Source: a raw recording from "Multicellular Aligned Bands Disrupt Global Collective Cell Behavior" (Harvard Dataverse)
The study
The authors confine primary pig aortic valve interstitial cells to microcontact-printed circular collagen islands on soft (~20 kPa) polyacrylamide gels and study how the cells organise and behave collectively. Other experiments image untreated islands daily, or deplete calcium with EDTA.

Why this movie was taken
It is one of several 24 h time-lapses of untreated islands, a set of recordings rather than a chosen example, so it may be uneventful. One island, nominally 400 µm across, is shown; the cell type is inferred from the paper. Grey is phase contrast. Red is the authors' overlay, inferred to be propidium iodide (dead-cell nuclei), reportedly applied at the start; its brightness is uncalibrated and changes across the whole experiment, so fading does not show recovery or clearance. 50 frames; 30 min per frame (0 to about 24.5 h) and about 1 µm per pixel are inferred. Culture age at the start is unknown; no stimulus is recorded. Grey was divided by each frame's median; the crop follows the island, any black margins lie outside the camera field, and abrupt whole-frame focus or shading changes are artefacts.

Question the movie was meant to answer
How do the arrangement, shape and movement of cells on a confined island change, if at all, over about a day, and where are red-marked nuclei found?

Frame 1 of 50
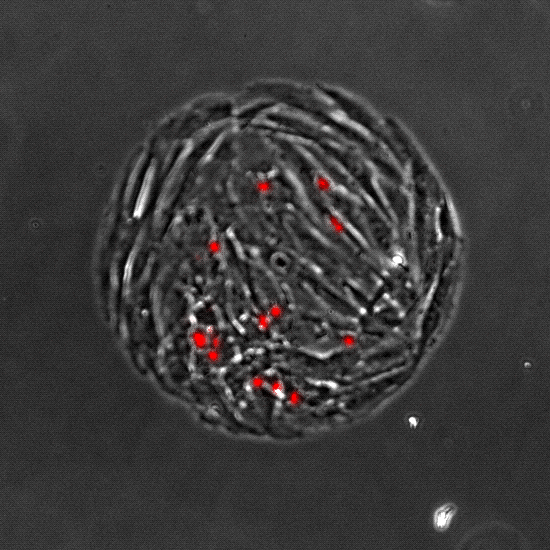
Valve interstitial cells are the fibroblast-like cells that maintain aortic valve matrix. They grip collagen through integrins, pull on it with actomyosin and, when activated, become strongly contractile myofibroblasts. Here they can adhere only to a printed collagen disc on soft gel, so the bare gel around it confines them. In other confined spindle-cell cultures, cells align with neighbours and with the boundary, and circular geometry forces misaligned spots, or defects, into the interior. The recording asks whether this arrangement holds, flows or loosens over a day without added stimulus, and where cells die.

The island starts already crowded and organised. Long, slender cells form a band that follows the rim around most of the circumference, while inside it a bundle of parallel cells cuts across the disc at an angle, so alignment is not circular throughout. Toward one side of the interior this order breaks down into short, granular, refractile material, probably rounded or dying cells and debris.

About a dozen nuclei carry the presumed propidium iodide signal, implying ruptured membranes. They lie inside the rim band, many of them in or near the disordered region, with a few among the aligned cells. One frame cannot say whether death caused the disorder or followed it, nor whether the cells are moving.

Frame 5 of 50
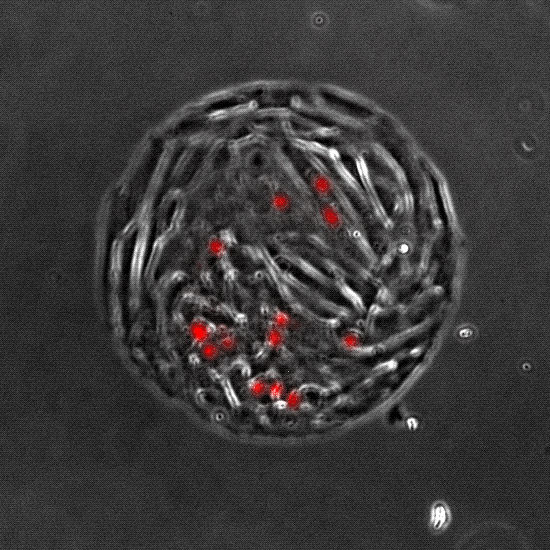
Living cells on the island are crawling and changing neighbours while the overall pattern holds. Over about two hours, individual spindles in the diagonal bundle and rim band shift, and thin or clustered ones separate into distinct strands, but the rim band keeps following the boundary and the bundle keeps its angle. Cell-cell alignment and confinement probably preserve the pattern as its members exchange places.

The same 13 or so marked nuclei can be followed, with no clear new ones. Dead cells cannot crawl, so those that move report forces from living neighbours. One nucleus in the upper interior is carried roughly 25 µm toward the centre and a central pair also shifts, while most move little. These unequal movements argue against the whole island rotating together.

Beside that carried nucleus, a smoother patch widens. Spindles may be leaving, exposing flatter cells or bare collagen, but a focus change contributes to the contrast and I cannot tell which.

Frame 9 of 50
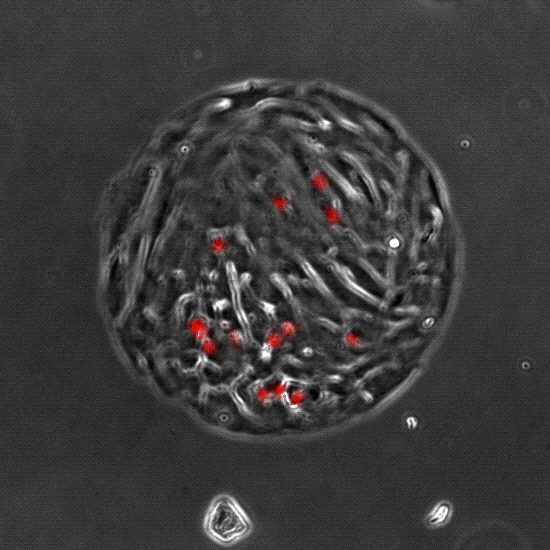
Part of the disordered region is rebuilding rather than only dying. Over about an hour, a living cell there draws out into a long, straight spindle running from beside the left interior marked nucleus toward the central marked pair. It lies more steeply than the diagonal bundle, so it has probably found adhesion and polarity along a local axis rather than joining its neighbours' alignment. Bundle cells keep shifting, yet their shared angle survives.

One cell near the upper rim probably divides. Two touching, refractile round bodies without the marker appear early in the interval, in line with the neighbouring spindles, and are gone half an hour later, as expected if daughters re-attach and flatten, though a floating doublet remains possible.

No clear new marked nucleus appears. The previously carried nucleus has stalled. In the central pair, one nucleus is carried roughly 15 µm along the bundle's direction while its partner barely moves, so the forces remain local. Faint strands across the smooth upper patch favour flattened cells over bare collagen there.

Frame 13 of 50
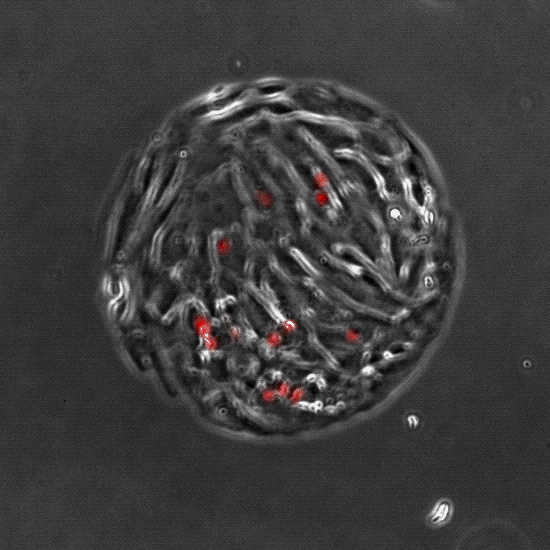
Cells on the rim are probably dividing, adding cells while the island keeps its pattern. At the upper rim a cell rounds and brightens, becomes two-lobed within half an hour, and then gives way to elongated spindles along the boundary. That sequence fits mitosis and re-spreading, with daughters taking up the local alignment. A left-rim cell also rounds and is two-lobed by the end, probably another division that is not yet finished.

Cells of the right and upper rim also slide counterclockwise along the boundary, at several micrometres per hour, while the interior does not turn with them as steadily. In the upper interior, living neighbours still push or drag dead nuclei. The lower of two marked nuclei is carried roughly 20 µm, about halving its distance to the nearly stationary upper one, while another moves about 15 µm toward the smooth patch, so the motion there remains local.

The steep spindle noted earlier did not last; a cell nearby now lies closer to the bundle's angle. Beaded, refractile fragments in the lower disordered region suggest blebbing or death. No clear new nucleus is marked, but dye applied only at the start may miss later deaths.

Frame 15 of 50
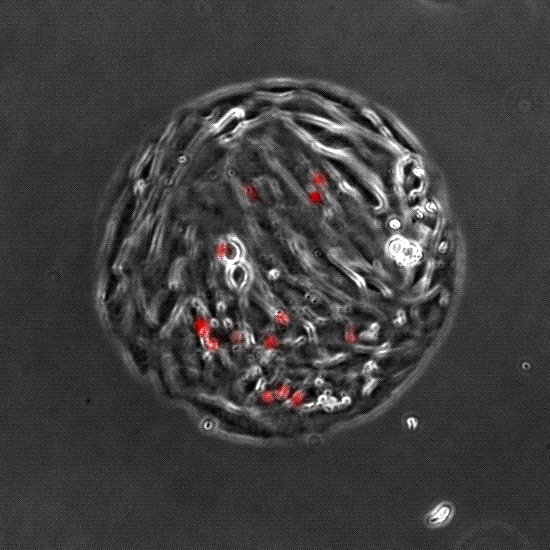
Living cells in both the rim and the interior are dividing, so the island is still adding cells. Beside the left interior marked nucleus, an unmarked cell swells into a smooth oval within half an hour and is two touching round bodies by the next frame. Rounding then pinching fits mitosis and cytokinesis. The marked nucleus barely moves, so it probably belongs to a dead neighbour or to debris lying on top. The two-lobed left-rim cell has flattened back into the band, which supports the earlier division reading.

Near the right rim, a paired round body appears and then becomes an irregular, beaded ring, perhaps blebbing daughters starting to re-spread. Just inward, another cell rounds up and turns into a knobbly cluster. Vigorous blebbing at the end of division or early apoptosis could each explain it; lack of marker does not settle which.

The bundle keeps its angle around these events. The dead nucleus nearest the smooth patch is carried about another 15 µm, while the upper pair hardly moves.

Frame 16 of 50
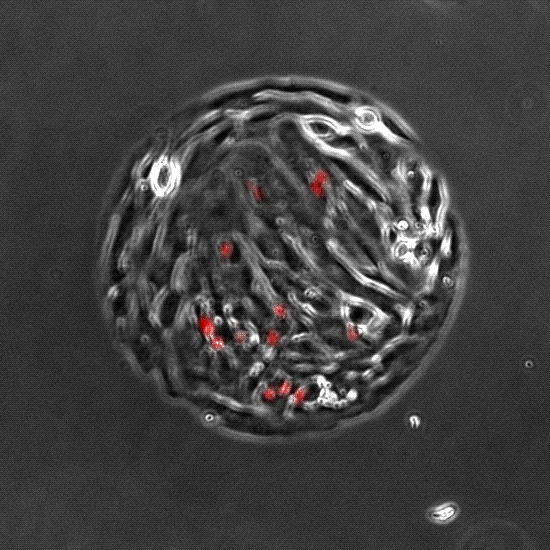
The interior division has probably finished: within half an hour the two round bodies beside the left interior marked nucleus have gone, leaving flatter cells and a clearer spindle nearby. The nucleus stays almost in place, as expected of a dead neighbour or debris rather than a daughter.

More cells are now rounding. One on the upper-left rim has become a bright, unmarked oval, probably entering mitosis, while two in the upper-right band swell but keep tapered ends, so they may be rounding up or re-spreading.

Near the right rim, the beaded ring has given way to elongated cells along the boundary, and the knobbly cluster has partly flattened. Both fit blebbing daughters re-adhering better than apoptosis, though small refractile blebs or debris remain.

Around these events the bundle keeps its angle. The upper pair of dead nuclei closes until touching, and the one by the smooth patch is drawn out along the bundle, probably squeezed or sheared by living neighbours. No new nucleus is marked.

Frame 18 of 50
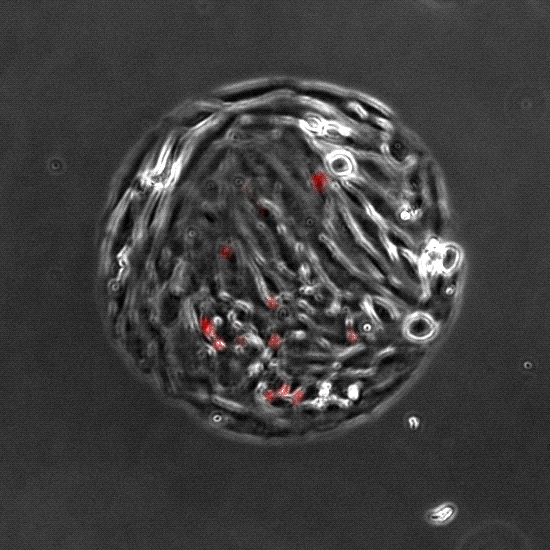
Cell division is now clustered in time: at least three cells probably complete it within this hour. The upper-left rim oval becomes a doublet, then strands along the boundary. One tapered cell in the upper-right band does the same, so it was rounding up rather than re-spreading, and its daughters are still bright and only partly flattened. A swollen cell beside the right interior marked nucleus pinches in two and flattens, while that nucleus stays put, as expected of a dead neighbour.

Two more unmarked cells have become large, smooth spheres, one beside the upper marked pair and one inside the lower-right rim, both probably in mitosis. Crowding and confinement evidently do not stop proliferation here. At the right rim, elongated cells round up and form a blebbing cluster, with division or early death both possible.

The bundle keeps its angle. The dead nucleus near the smooth patch stretches along it, then separates into two faint pieces roughly 30 µm apart, probably pulled apart by living neighbours; the fading itself is uninterpretable. No new nucleus is marked.

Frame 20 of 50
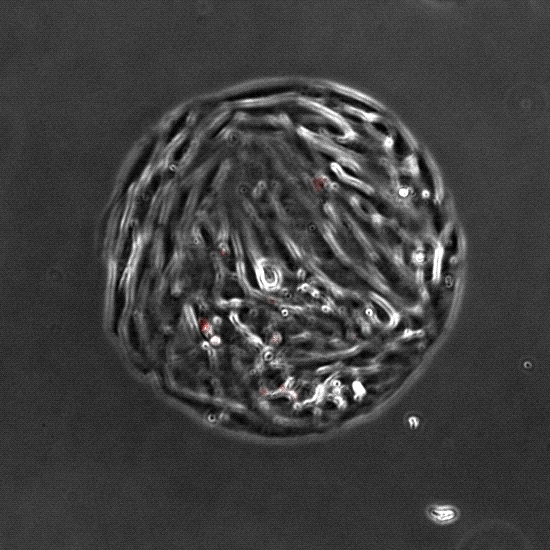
Several divisions are finishing and the daughters are rejoining the local cell pattern. The sphere inside the lower-right rim becomes a doublet in place within half an hour, then flattens by the end, confirming the earlier mitosis reading. The sphere beside the upper marked pair also disappears. A doublet appears about 40 µm farther along the bundle, with its axis parallel to it, and then gives way to spindles. It is probably the same cell, but that displacement leaves room for a neighbour's division.

At the right rim, the blebbing cluster compacts and a straight, bright spindle emerges along the boundary. That favours re-spreading over death, although a small round body remains. The bright upper-left daughters have thinned into the rim band, so the burst is ending there.

One more unmarked cell, just above the central marked nuclei, has become a bright oval with a tapered end, perhaps entering mitosis. The bundle keeps its angle. The stretched nucleus near the smooth patch is no longer detectable while the marker dims everywhere, so this shows neither clearance nor recovery; no new nucleus is marked.

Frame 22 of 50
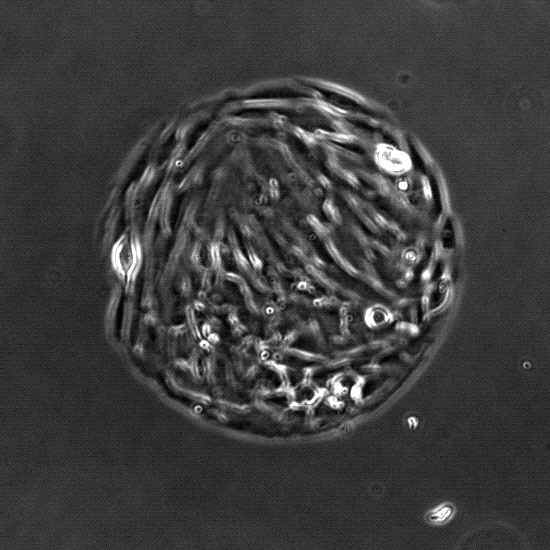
Cell rounding continues, so the division burst has not ended across the island. Just inside the upper-right rim, an unmarked cell becomes an oval with a small bleb within half an hour, then a larger, brighter body that may be starting to divide. At the lower end of the diagonal bundle, a hairpin-shaped cell shortens into a compact sphere. On the left rim a spindle swells but keeps both tapered ends along the boundary, as in early mitotic rounding. None has clearly pinched in two, so contraction or detachment remains possible.

The oval above the centre shrinks to a crescent and then gives way to spindles. No doublet was seen, so it may have divided between frames or simply re-spread. The right-rim spindle has broken up into curved, beaded strands.

The bundle keeps its angle. Propidium iodide signal is undetectable across the island from the first half hour, so deaths can no longer be located, although refractile bodies persist in the disordered region.

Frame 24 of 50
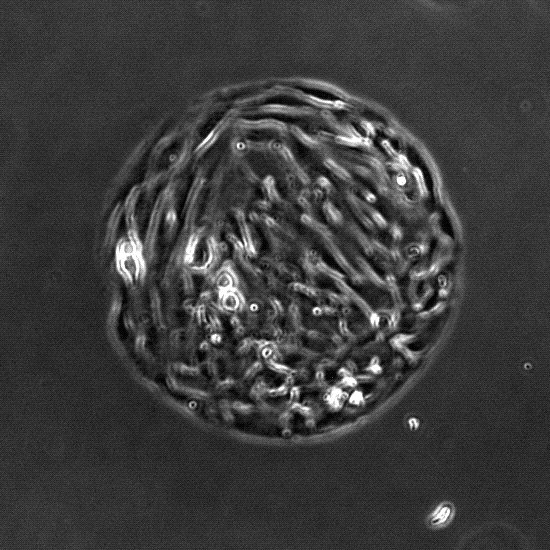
Dividing cells are still being added, and their daughters rejoin the local pattern. The left-rim spindle loses its tapered ends within half an hour, then becomes a doublet lying along the boundary, confirming mitotic rounding. Its division axis follows its earlier long axis, so neighbours and the rim probably bias spindle orientation. The upper-right oval narrows and gives way to irregular strands along the rim; division is likely, though no clear doublet was seen.

In the left interior, a doublet appears within half an hour where no sphere had been visible. Rapid rounding and division of a local spindle is plausible, but so is a drifting pair. The cell just above it is now rounding too. Farther down, beside the lower-left debris, a bright knobbly cluster is present for a single frame and gone half an hour later; it could be a blebbing cell that re-spread or loose debris.

The sphere at the bundle's lower end shrinks beside a long, aligned spindle; re-spreading fits, but division is unproven. Meanwhile, a long strand in the lower right is lost among shorter pieces and compact refractile bodies. Retraction or death could explain this, and focus may contribute. The bundle keeps its angle.

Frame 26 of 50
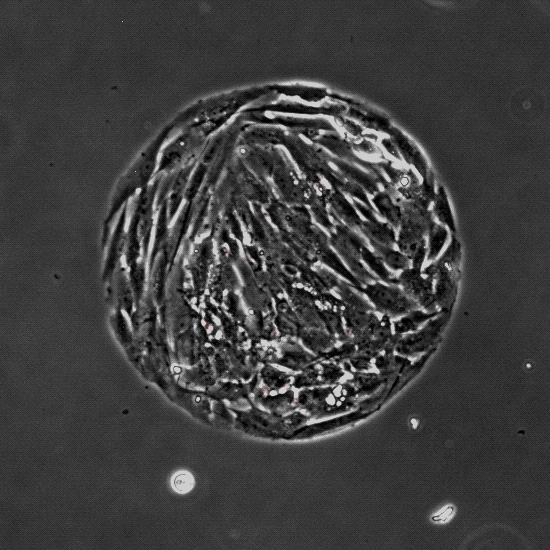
Daughter cells are settling back into the layer. Within half an hour the left-rim doublet thins into the boundary band, and the left interior doublet gives way to flatter cells with a clear spindle nearby, favouring division over a drifting pair. Along the bottom rim a long spindle appears and persists, so a living cell has probably extended or moved along the boundary there.

A sharp refocus then shows flattened, nearly continuous cells, including across the smooth upper patch, so bare collagen is now unlikely there. Steep left-hand cells and the diagonal bundle converge near the top, where two alignments meet, as they already did before the refocus. The lower region holds spread cells among refractile droplets, so I earlier overstated its disorder.

Faint propidium iodide signal reappears where nuclei were last marked, including the upper pair in the bundle and the rows beside the lower droplet clusters. These are probably the same dead nuclei still lodged in place rather than new deaths. The rounded left interior cell is no longer seen, and a sphere appears over bare gel: detachment is possible, but so are re-spreading and an unrelated floating cell.

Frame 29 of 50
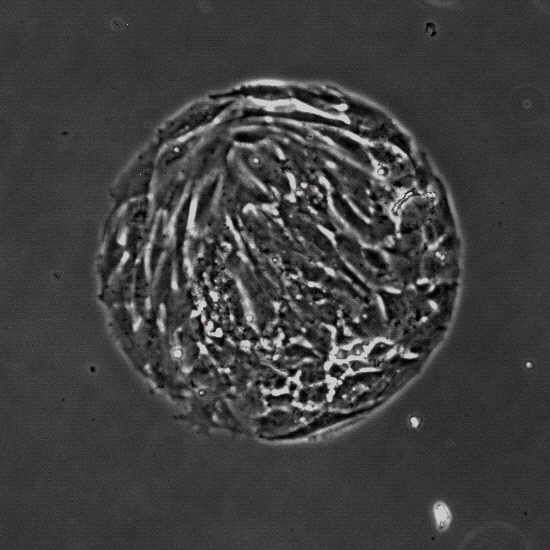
Living cells are now reshaping the seam where the steep left-hand cells meet the diagonal bundle. Over about 1.5 hours, spindles near the top come to sweep over the seam in a more continuous arc parallel to the rim, softening its sharp corner. Cells there are probably turning and sliding until neighbours and boundary agree. The bundle below keeps its angle.

The bright cells in the upper-right band thin back into strands, which fits re-spreading. No clear doublet appears, so division may be slowing.

In the lower right, a flattened cell becomes outlined by bright borders, then gives way to a branched refractile network as the nearby droplet cluster breaks up. Contracting borders or displaced debris could explain this. The lower-left edge turns ragged with short fringes, perhaps retraction fibres left as cells pull inward, although the disc remains covered.

Faint propidium iodide signal stays near the same debris clusters. The sphere over bare gel was gone within half an hour, so it was floating or barely attached and is weak evidence of detachment from this island.

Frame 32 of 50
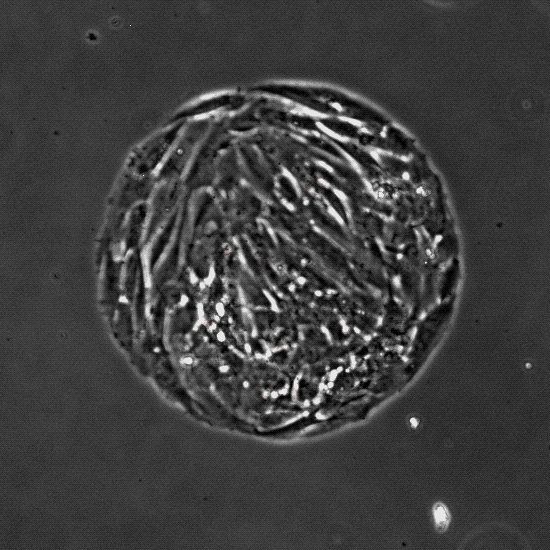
Living cells are migrating along the rim and re-covering it. Over about 1.5 hours a long spindle pressed against the upper boundary slides counterclockwise toward the left side at roughly 30 µm per hour, its leading end advancing over the edge ahead of it. The ragged lower-left edge becomes smooth again, and long spindles and a curved strand follow the boundary there. If the fringes marked retraction, as I suggested earlier, it was brief and local; cells probably re-spread until bare gel stopped them.

In the upper interior, a lens-shaped cell with bright borders appears within half an hour. A similar cell later lies about 35 µm down the bundle, so it may have slid along its neighbours, although cells could have been exchanged. The faint marked nuclei beside this path barely move, suggesting local crawling past lodged debris. The bundle and left-hand cells still converge below the rim arc.

The lower-right refractile network persists for half an hour, then breaks into short beaded pieces, favouring rearranging debris or rounded cell edges over stable cell borders. No clear division is seen.

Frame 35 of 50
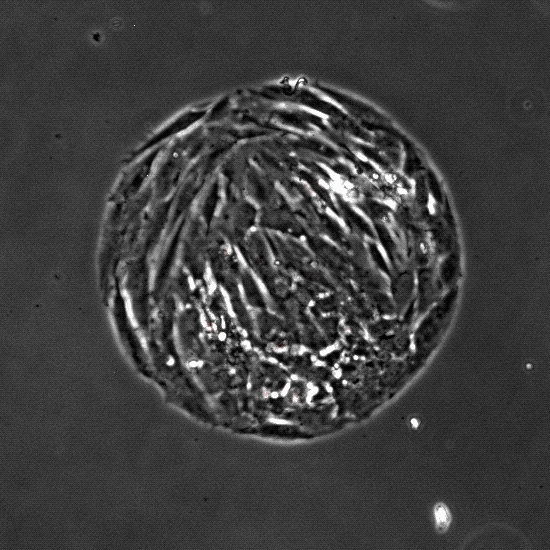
Living cells are streaming along the rim and linking the steep left-hand group to the upper band. The edge-hugging spindle keeps sliding counterclockwise from the top toward the left side at roughly 30 µm per hour, others on the left rim move the same way, and the interior does not turn with them. Over the same 1.5 hours, spindles flanking the seam turn and slide into a more continuous arch beneath the upper boundary, while the bundle keeps its angle. The two alignments still meet at an apex inside the arch, so the mismatch is probably being bent around rather than removed.

Just below the apex, flattened cells now show clear borders, including one that crosses the bundle's axis. A hairpin-shaped edge has probably spread sideways there, though contrast varies. Nearby, two short segments beside the left interior marked nucleus become one long, steep spindle within half an hour and remain so for another hour, outlining a more stable local alignment. The faintly marked nucleus itself stays put.

In the upper-right bundle, a spindle gives way to a bright, irregular mass in the last half hour. Mitotic rounding, contraction or early death could explain it; no doublet is visible.

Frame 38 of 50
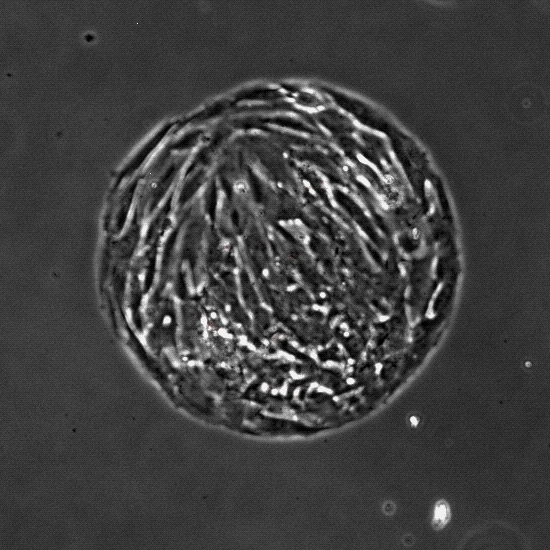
Living cells are adding strands to the arch under the upper rim while the fan beneath it stays in place. Over 1.5 hours, spindles there lengthen and join into several parallel curved strands, and the left-hand cells continue this curve down their side. These rim cells keep sliding counterclockwise, the edge spindle having now passed to the upper-left boundary, so the band holds its shape while its members move through it. Steep cells and the bundle still diverge from an apex inside the arch, so neighbours are probably bending the mismatch rather than resolving it.

Below the apex, the border crossing the bundle gives way within half an hour to strands along the bundle, so the sideways spreading I proposed was brief at most. The upper-right mass also becomes aligned spindles in that time, favouring contraction or division with re-spreading over death.

In the central bundle, a spindle gives way to a bright two-lobed body, then a wedge with a beaded edge; rounding and re-spreading, division or retraction all fit. The faintly marked left interior nucleus stays put beside thinner steep strands, and debris persists below. A shallow notch at the lower-left rim closes, probably as edge cells slide and spread into it.

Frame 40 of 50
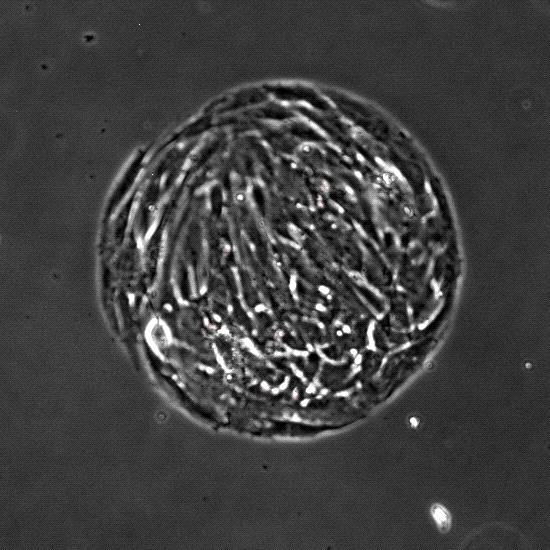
A cell just inside the lower-left rim is rounding, so division may not have stopped late in the recording. Within the last half hour, spindles and compact bright bodies there give way to a large, unmarked oval with thick bright borders, tapered ends and a thin process trailing inward. Early mitosis fits, but contraction or partial detachment would look similar, and it has not pinched in two.

In the central bundle, the wedge becomes short parallel spindles within half an hour, then partly flattens, favouring re-spreading, possibly after division, over death. At the top rim, another cell with bright borders is conspicuous for half an hour and then flattens among its neighbours.

The rim band loosens locally as its cells move. On the upper left, the trailing end of the edge spindle stands clear of the cell behind it, and this step shifts counterclockwise down the boundary with the rest of the spindle, so whole-cell sliding explains it better than retraction alone. The innermost arch strand also breaks up, so the arch is not a fixed structure; the fan beneath persists.

Faint marked nuclei remain beside the upper-bundle debris, still close to where the upper pair was first marked.

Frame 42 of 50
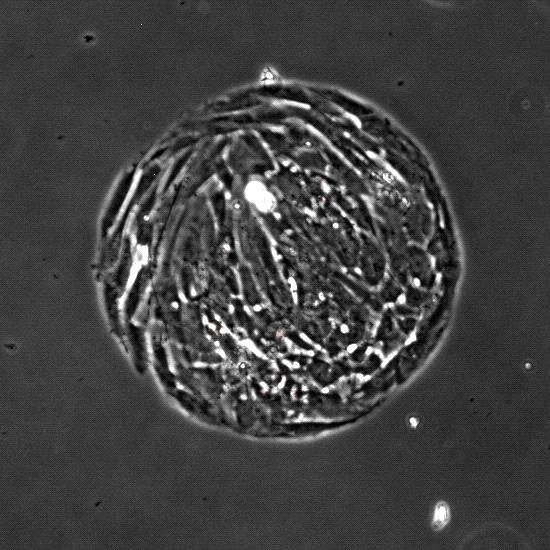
Cell division is clearly continuing late in the recording. The oval inside the lower-left rim pinches into two touching bodies along the boundary within half an hour, then gives way to flattened spindles there by the next frame, confirming mitosis over contraction or detachment. Just below the apex, another unmarked cell goes from spread to sphere in half an hour and to a bright doublet in the next. Its axis lies roughly along the adjacent bundle, again suggesting that neighbours bias division orientation.

On the left rim, a spindle thickens into a bright body but keeps a long tail along the boundary, perhaps early rounding or retraction. The upper-left step becomes smoother while a spindle end stands out farther down the rim, consistent with cells sliding along the edge.

Above the doublet, a broad cell with clear borders now fills the apex, yet the fan persists around it. A refractile cluster appears at the top edge in the last half hour; it could be an expelled cell, a blebbing one or settled debris.

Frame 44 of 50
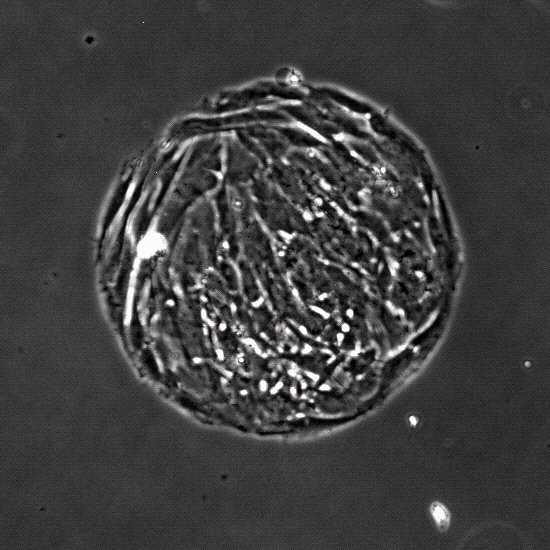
The division below the apex is finishing, while a left-rim cell is probably entering mitosis. Within half an hour the doublet flattens, leaving a small loop-shaped body beside spread cells. By the next frame slender strands lie there along the bundle, so the daughters have probably re-adhered and taken up local alignment.

The left-rim cell first swells into a bright-bordered oval, then becomes a compact, highly refractile sphere. This favours mitotic rounding over the simple retraction I considered, though it has not pinched in two. A long, bright tail still runs down the boundary; it could be a retained process or a neighbouring spindle.

At the apex, the broad cell's outline gives way to a steep, branched border between flat cells, yet the fan persists and long strands again form the arch above it. The projecting spindle end farther down the left rim merges into a smoother edge. The refractile body at the top edge shifts roughly 25 µm along the rim, then stays there, rounder, suggesting a loosely attached cell or debris.

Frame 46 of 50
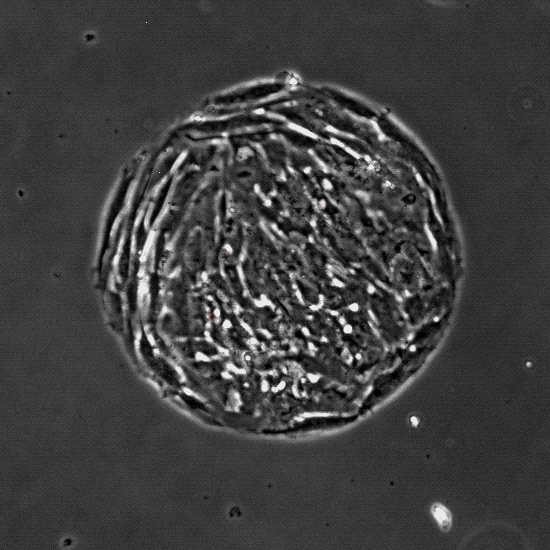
The left-rim cell is re-spreading, probably after dividing. Within half an hour its sphere has gone, and a long, bright spindle runs along the boundary with a small beaded body beside it. By the next frame, several thinner parallel strands occupy that stretch. Two daughters flattening into the band would explain this, but no doublet was caught, so a cell that rounded and re-spread without dividing is not excluded.

These strands now continue into the lower-left rim, so living cells on that side form a more continuous aligned band; the upper arch also gains parallel strands.

Below the apex, the branched border breaks up within half an hour and a straighter, steep seam lies there by the end. Flat cells there keep exchanging contacts, yet the fan persists. Along the lower-right rim, a long spindle gives way to shorter, irregular edges, probably by retraction or spreading.

The faint marked nuclei stay beside their debris, and the body at the top edge remains lodged.

